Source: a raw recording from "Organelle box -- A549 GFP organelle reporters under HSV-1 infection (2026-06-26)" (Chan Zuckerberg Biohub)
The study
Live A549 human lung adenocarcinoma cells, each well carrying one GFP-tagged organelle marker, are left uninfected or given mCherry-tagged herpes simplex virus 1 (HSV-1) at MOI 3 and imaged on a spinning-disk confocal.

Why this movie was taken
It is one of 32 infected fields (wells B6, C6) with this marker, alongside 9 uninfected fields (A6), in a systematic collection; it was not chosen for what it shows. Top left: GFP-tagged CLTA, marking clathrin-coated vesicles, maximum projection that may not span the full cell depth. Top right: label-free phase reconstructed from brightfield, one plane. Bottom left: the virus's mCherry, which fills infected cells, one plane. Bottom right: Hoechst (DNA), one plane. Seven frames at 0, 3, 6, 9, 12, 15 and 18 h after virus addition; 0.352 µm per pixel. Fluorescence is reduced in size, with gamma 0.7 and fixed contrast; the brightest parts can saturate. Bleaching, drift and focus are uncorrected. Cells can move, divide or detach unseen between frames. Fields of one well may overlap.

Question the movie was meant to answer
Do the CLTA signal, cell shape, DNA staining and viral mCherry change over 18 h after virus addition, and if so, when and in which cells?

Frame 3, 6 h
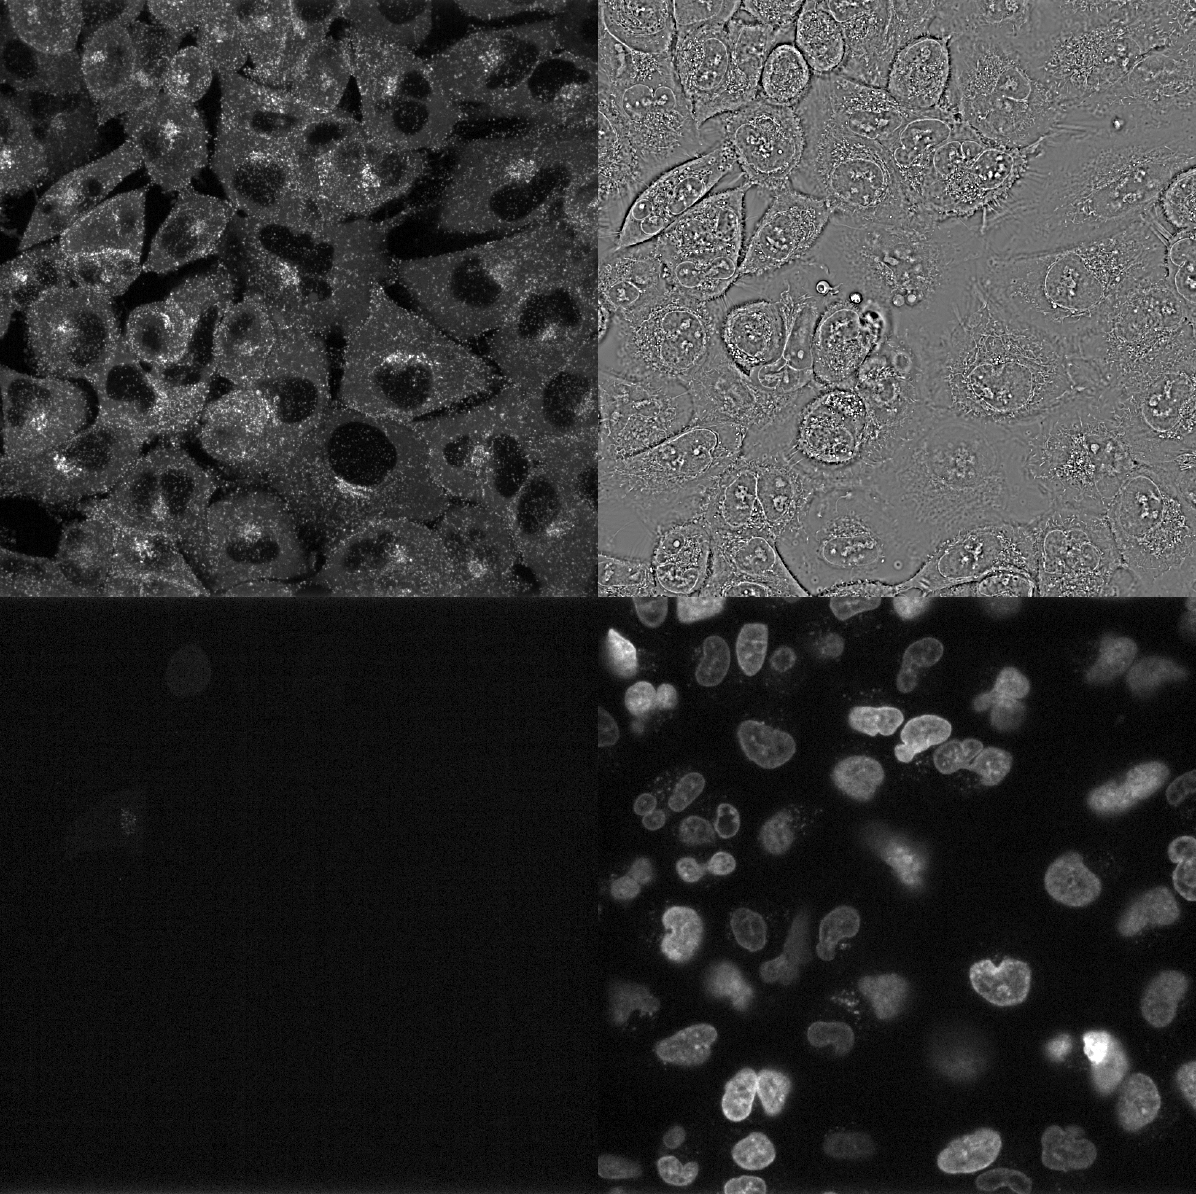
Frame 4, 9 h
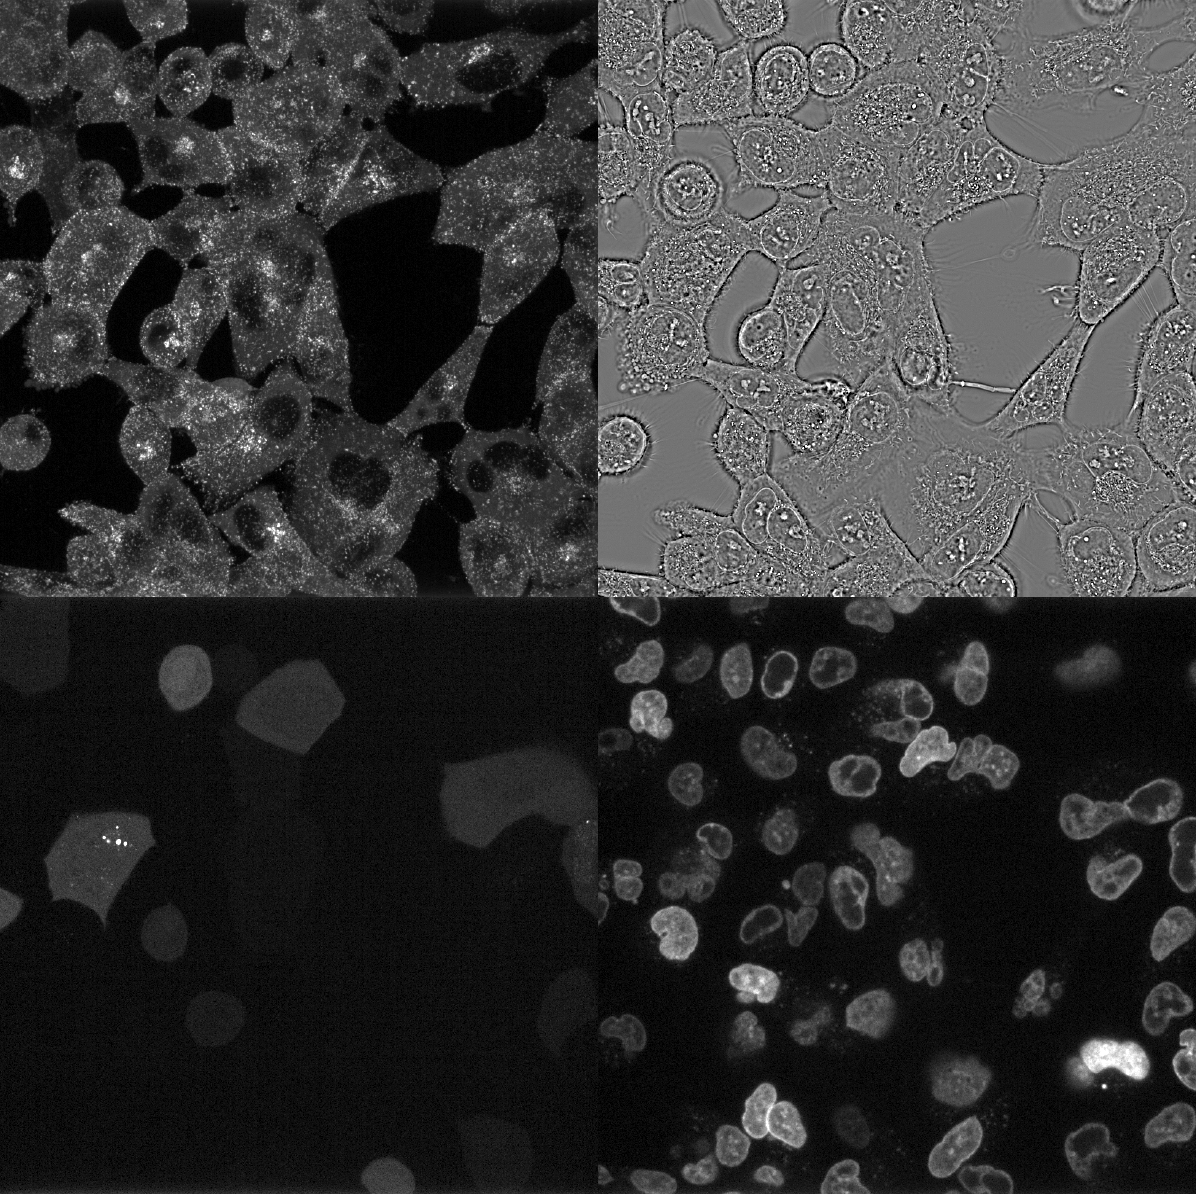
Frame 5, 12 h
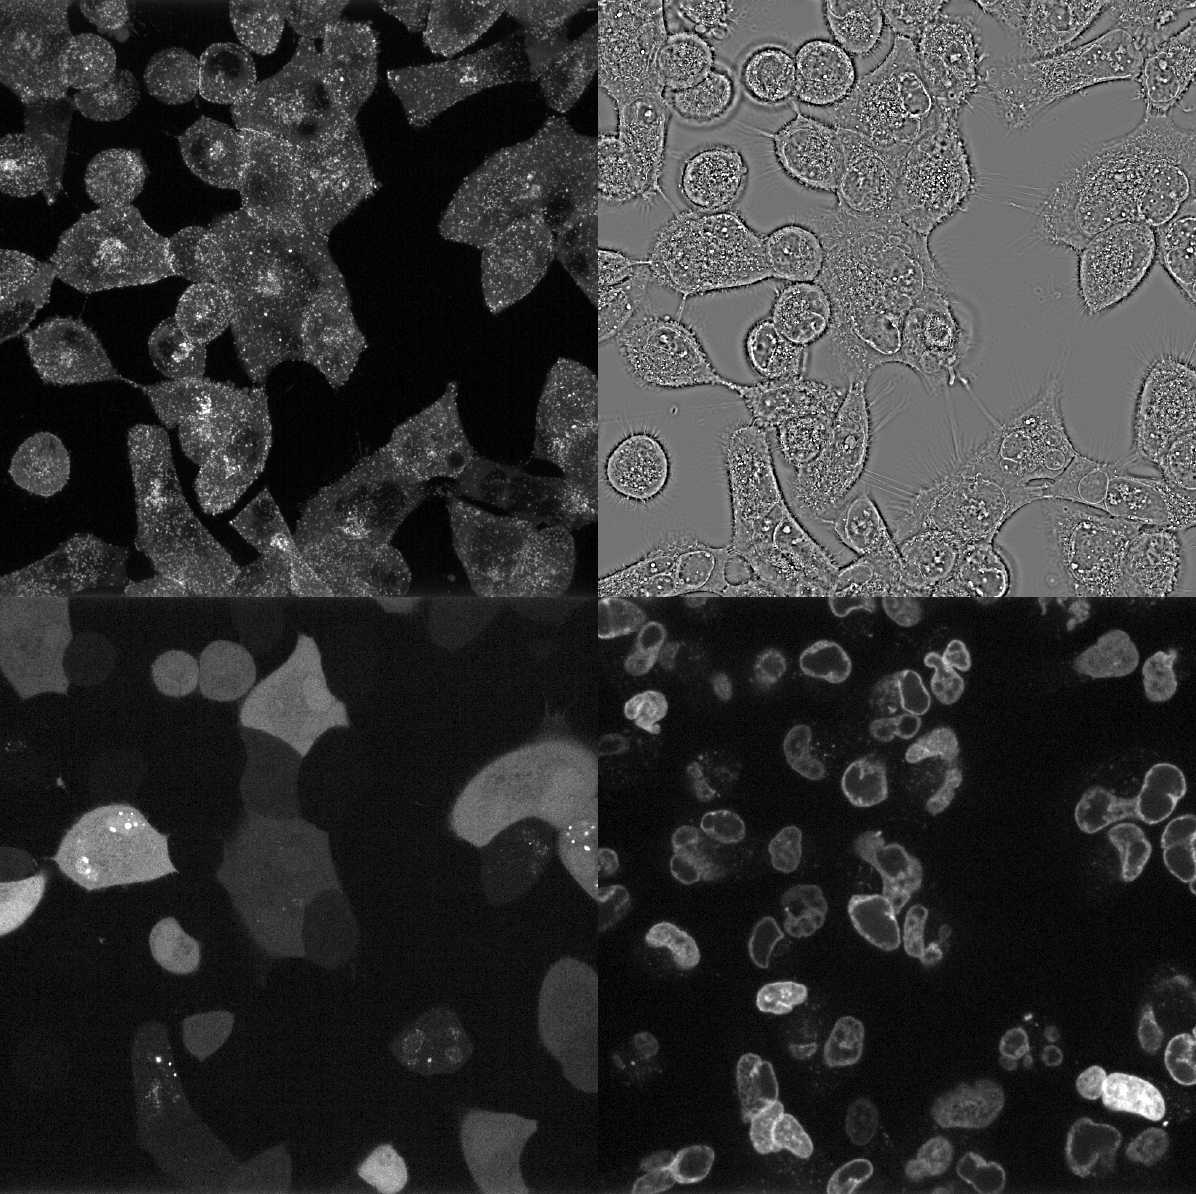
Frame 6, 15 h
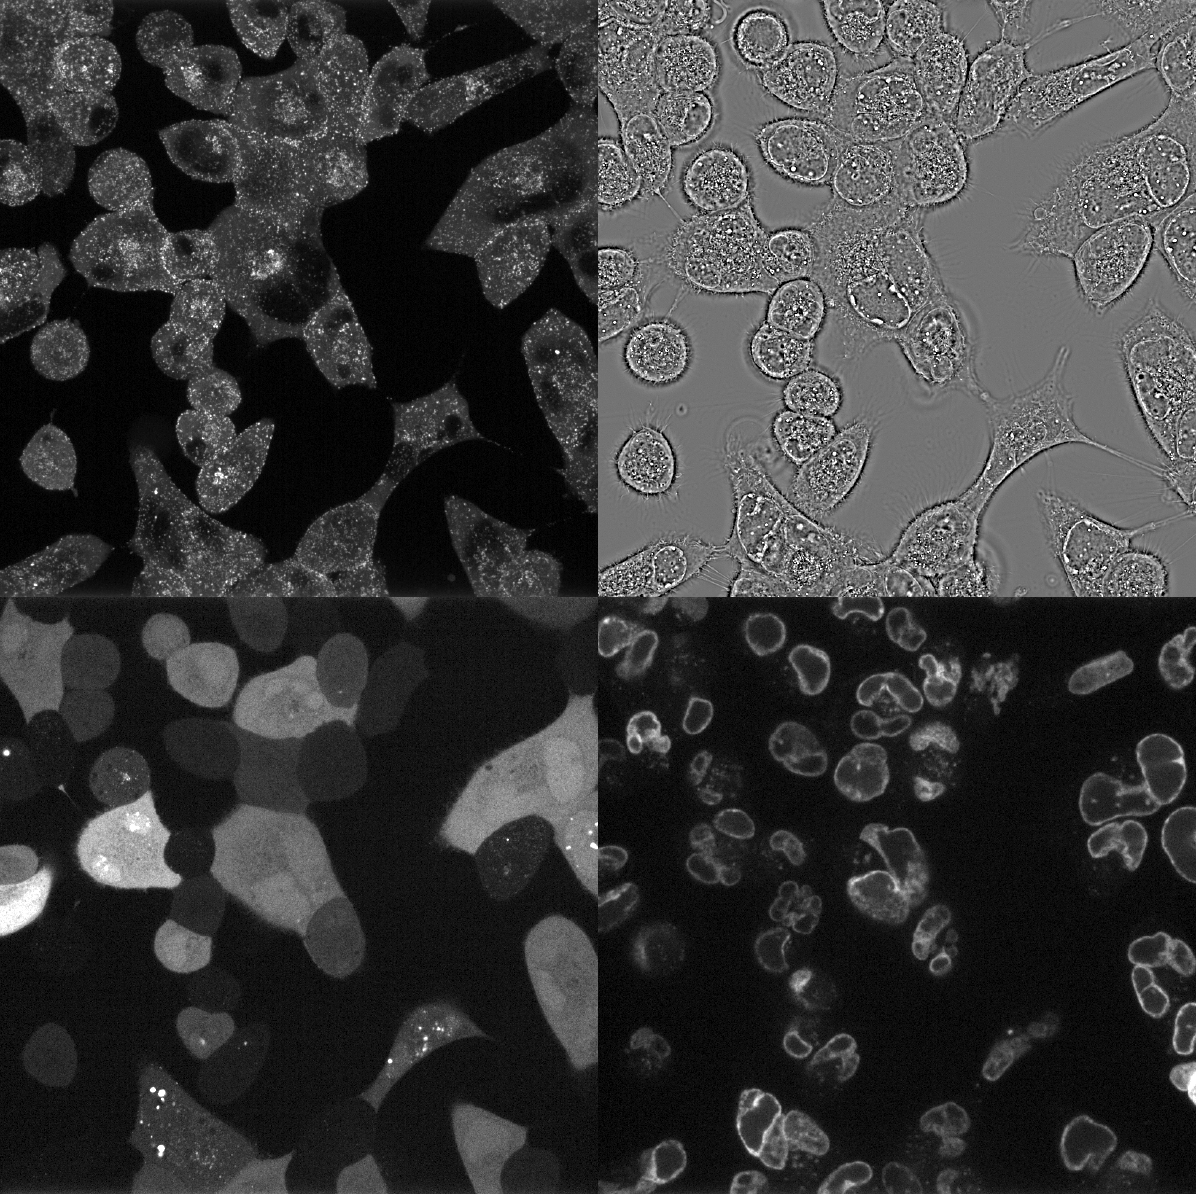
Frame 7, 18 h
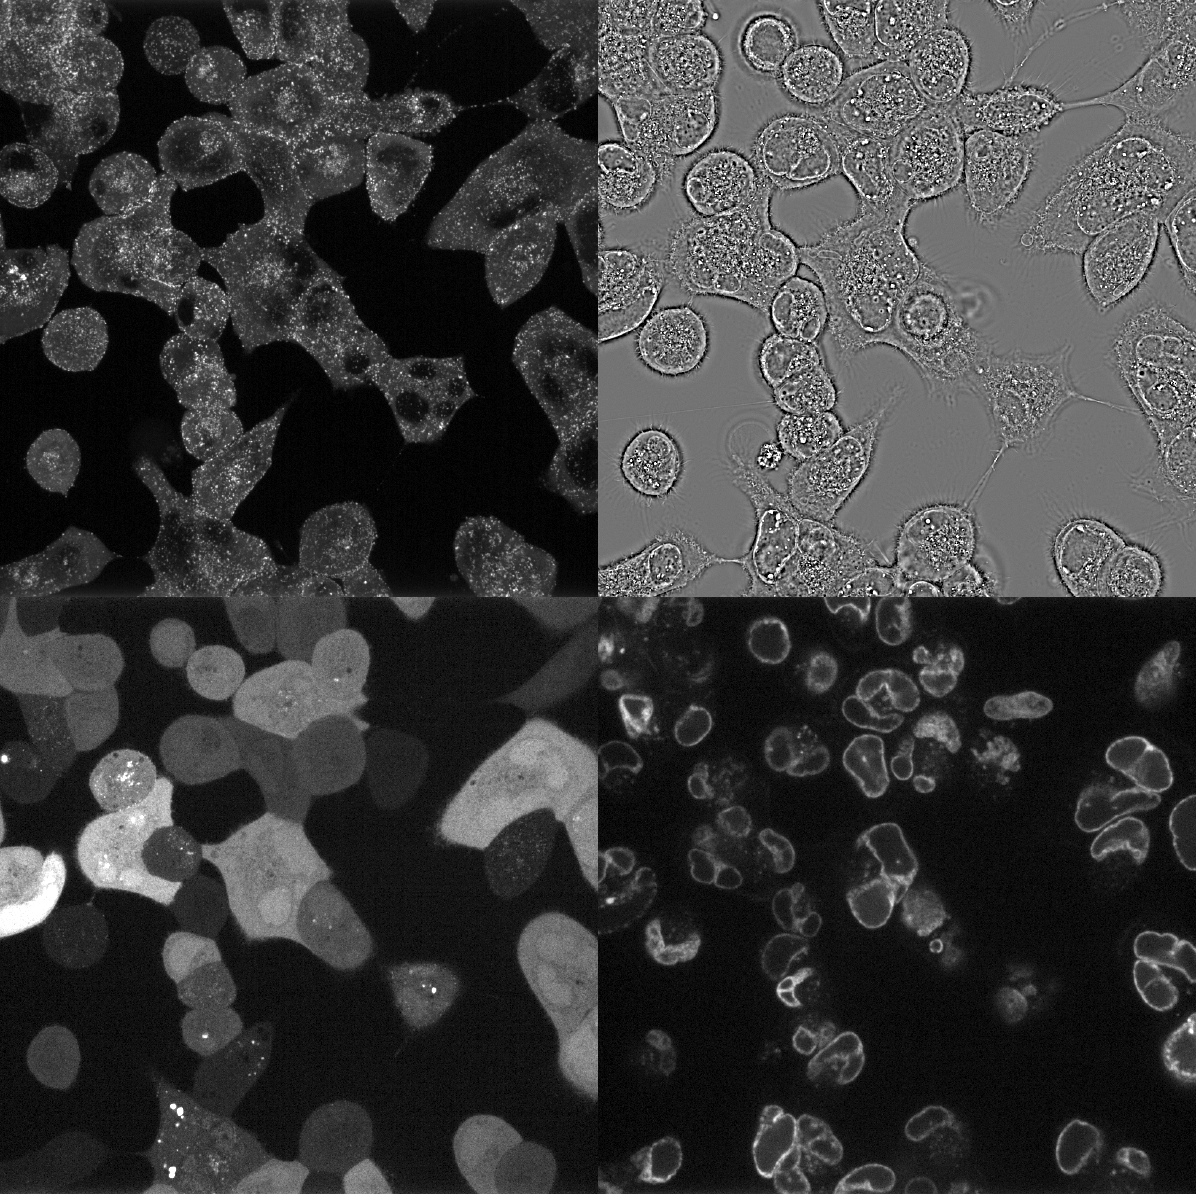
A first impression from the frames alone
Fine nuclear mCherry granules become a few large foci within 3 h, then separate groups, inside a hollow nucleus. Seen: faint granules lie in the nuclear region at 6 h, a compact set of bright foci at 9 h, and at least two groups at 12 h. The pattern is broader and more irregular at 15-18 h, while diffuse mCherry also fills the cell. The background says only that mCherry fills infected cells, so foci are unexplained. Inference: a tagged viral protein may assemble or aggregate in the nucleus, or mCherry may partition into a compartment. Granules this early, at the first detectable expression, make lysosomal build-up of old mCherry less likely in this cell.

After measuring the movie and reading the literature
Herpes red signal clumps inside hollowed nuclei
In one herpes-infected lung cell the virus's red label first shows as fine grains in the nucleus and three hours later as five larger clumps; a change from grains to clumps was followed in only one other cell, and the 'second group' of clumps lies in a different nucleus of what looks like a fused cell.

First, what cannot be tested: the mCherry construct is not stated, mCherry has no z-stack here, and there is no co-stain or fast imaging. What the clumps are, and whether grains merge into them, is therefore open.

What is seen is narrower than the first account. In the angular cell, mCherry at 6 h is granular within the nucleus (s.d. 19, against 4.4 in cytoplasm and a 99th percentile of 9.6 in random patches) and stops at the Hoechst rim. At 9 h the same cell has five saturated foci inside the nuclear outline, three in the dark interior and two on the rim. GFP at those foci is no higher than in the rest of the nucleus. One other cell was followed from 6 h and also went from grains to larger foci, so the sequence stands at 2 of 2 cells. In a B_6_1 nucleus a grainy phase at 9 h gave way to large blobs, but grains were visible again at 18 h; another gained small spots late. Coarsening is not steady or universal.

The 'separate groups' are not one group dividing: at 12 h the second lies in its own Hoechst-ringed nucleus (one cell). The red territory doubled between 6 and 9 h and a GFP boundary vanished, so fusion with a neighbour is likely but inferred. The 15-18 h pattern is masked by rising diffuse signal.

Foci occur in 4 of 4 infected fields and 0 of 2 uninfected fields, apart from a few faint specks outside cells in one control. About 336 of 432 detections are in nuclei, which make up 41-60% of the area; about 22% are not. Only about 143 of 509 mCherry-positive nuclei have them.

Could the image processing do it? mCherry and Hoechst are single planes, not projections or averages, so projection cannot place foci in nuclei. A changed focal plane between frames could alter which bodies are seen, and saturation and reduced image size inflate and merge bright spots. Gamma is identical in all frames.

Nearest opened paper: PMC3432071, where fluorescent VP26 forms nuclear aggregates early or late depending on tag. VICE domains are the main rival. Evenly filled cells, and the low aggregation of monomeric red tags, count against VP26. The likeliest live-imaging precedents could not be opened. I judge this a new case of a known kind; its use is as a caution that this reporter does not simply fill cells.

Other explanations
1) Free or misfolded mCherry caught in protein-quality-control (VICE) sites, or enriched in replication compartments: about 28%. For: diffuse red coexists; late nuclei are brighter than cytoplasm. Against: VICE domains reported by 3 h with little later size change; compartment filling should be smoother and larger.
2) Lysosomal or other bodies above or below the nucleus: about 10% for this cell. For: no z-stack; 22% of pooled detections outside nuclear masks; a clear cytoplasmic cluster in C_6_3. Against: grains stop at the Hoechst rim and appear with first expression.
3) Change of focal plane between 6 and 9 h, so that different bodies are sampled: about 8% as a full account. Not excluded without z-stacks; two followed cells changing the same way argues mildly against.
4) One group or nucleus splitting in two: under 8%; each group has its own Hoechst ring.
5) Bleed-through, gamma or noise: under 4%.
6) Mixed virus stock or reporter states explaining focal and diffuse cells: untested.

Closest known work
NEAREST OPENED: PMC3432071 (passages): HSV-1 with fluorescent VP26 forms nuclear aggregates dependent on tag, cell type and time; assemblons from 6 h, prominent at 16 h; often without capsids. Same: virus, place, timing, form. Differs: known tag; a 3 h change within one cell was not in the passages read. Left as new: only this reporter, A549 cells, a same-cell grain-to-foci change in 2 cells, and foci in a further nucleus of one apparently fused cell.
PMC4664988 (opened, passages): review; individual capsid puncta versus large assemblons, more with dimerizing tags. Same: two size classes. Differs: known fusions, fixed cells in the figure passage read.
PMC2752995 (opened, passages): VICE domains with chaperones and misfolded protein. Differs: form by 3 h, little size change.
PMC8123221 (abstract only): ICP4 condensates; different protein.
PMC5378911, PMC5473834, PMC6832731 (abstracts only): chromatin pushed to the rim, the hollow nucleus.
de Oliveira 2008 (PMC2346754) and Sugimoto 2008 (PMC2395178), judged from titles in a check, could not be opened; same-cell coarsening may already be published there.

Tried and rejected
The whole-field detector (z>8) found no interior foci at 6 h even in the visible case, and the nucleus census also gave 0 of 17 at 6 h, so both are insensitive there and their zeros do not count. A low-threshold peak count (82, 125) took in noise and cell edges and was discarded. Some Hoechst masks in the size table were incomplete (main 15 h, 48 µm²; others at 18 h), so late counts are not used. Summed intensities discarded for saturation. Measurements against a clean reading: mean Hoechst at all main-field detections exceeds the nuclear median (82 v 59 at 15 h, 78 v 58 at 18 h), so late foci are not generally in chromatin-free space and some Hoechst-channel overlap is not excluded; GFP at detections slightly exceeds the cell mean in 4 of 16 infected frames (main 18 h; B_6_1 15 h; C_6_3 15 h and C_6_13 15 h), so bleed-through was excluded only for the five foci and by controls.

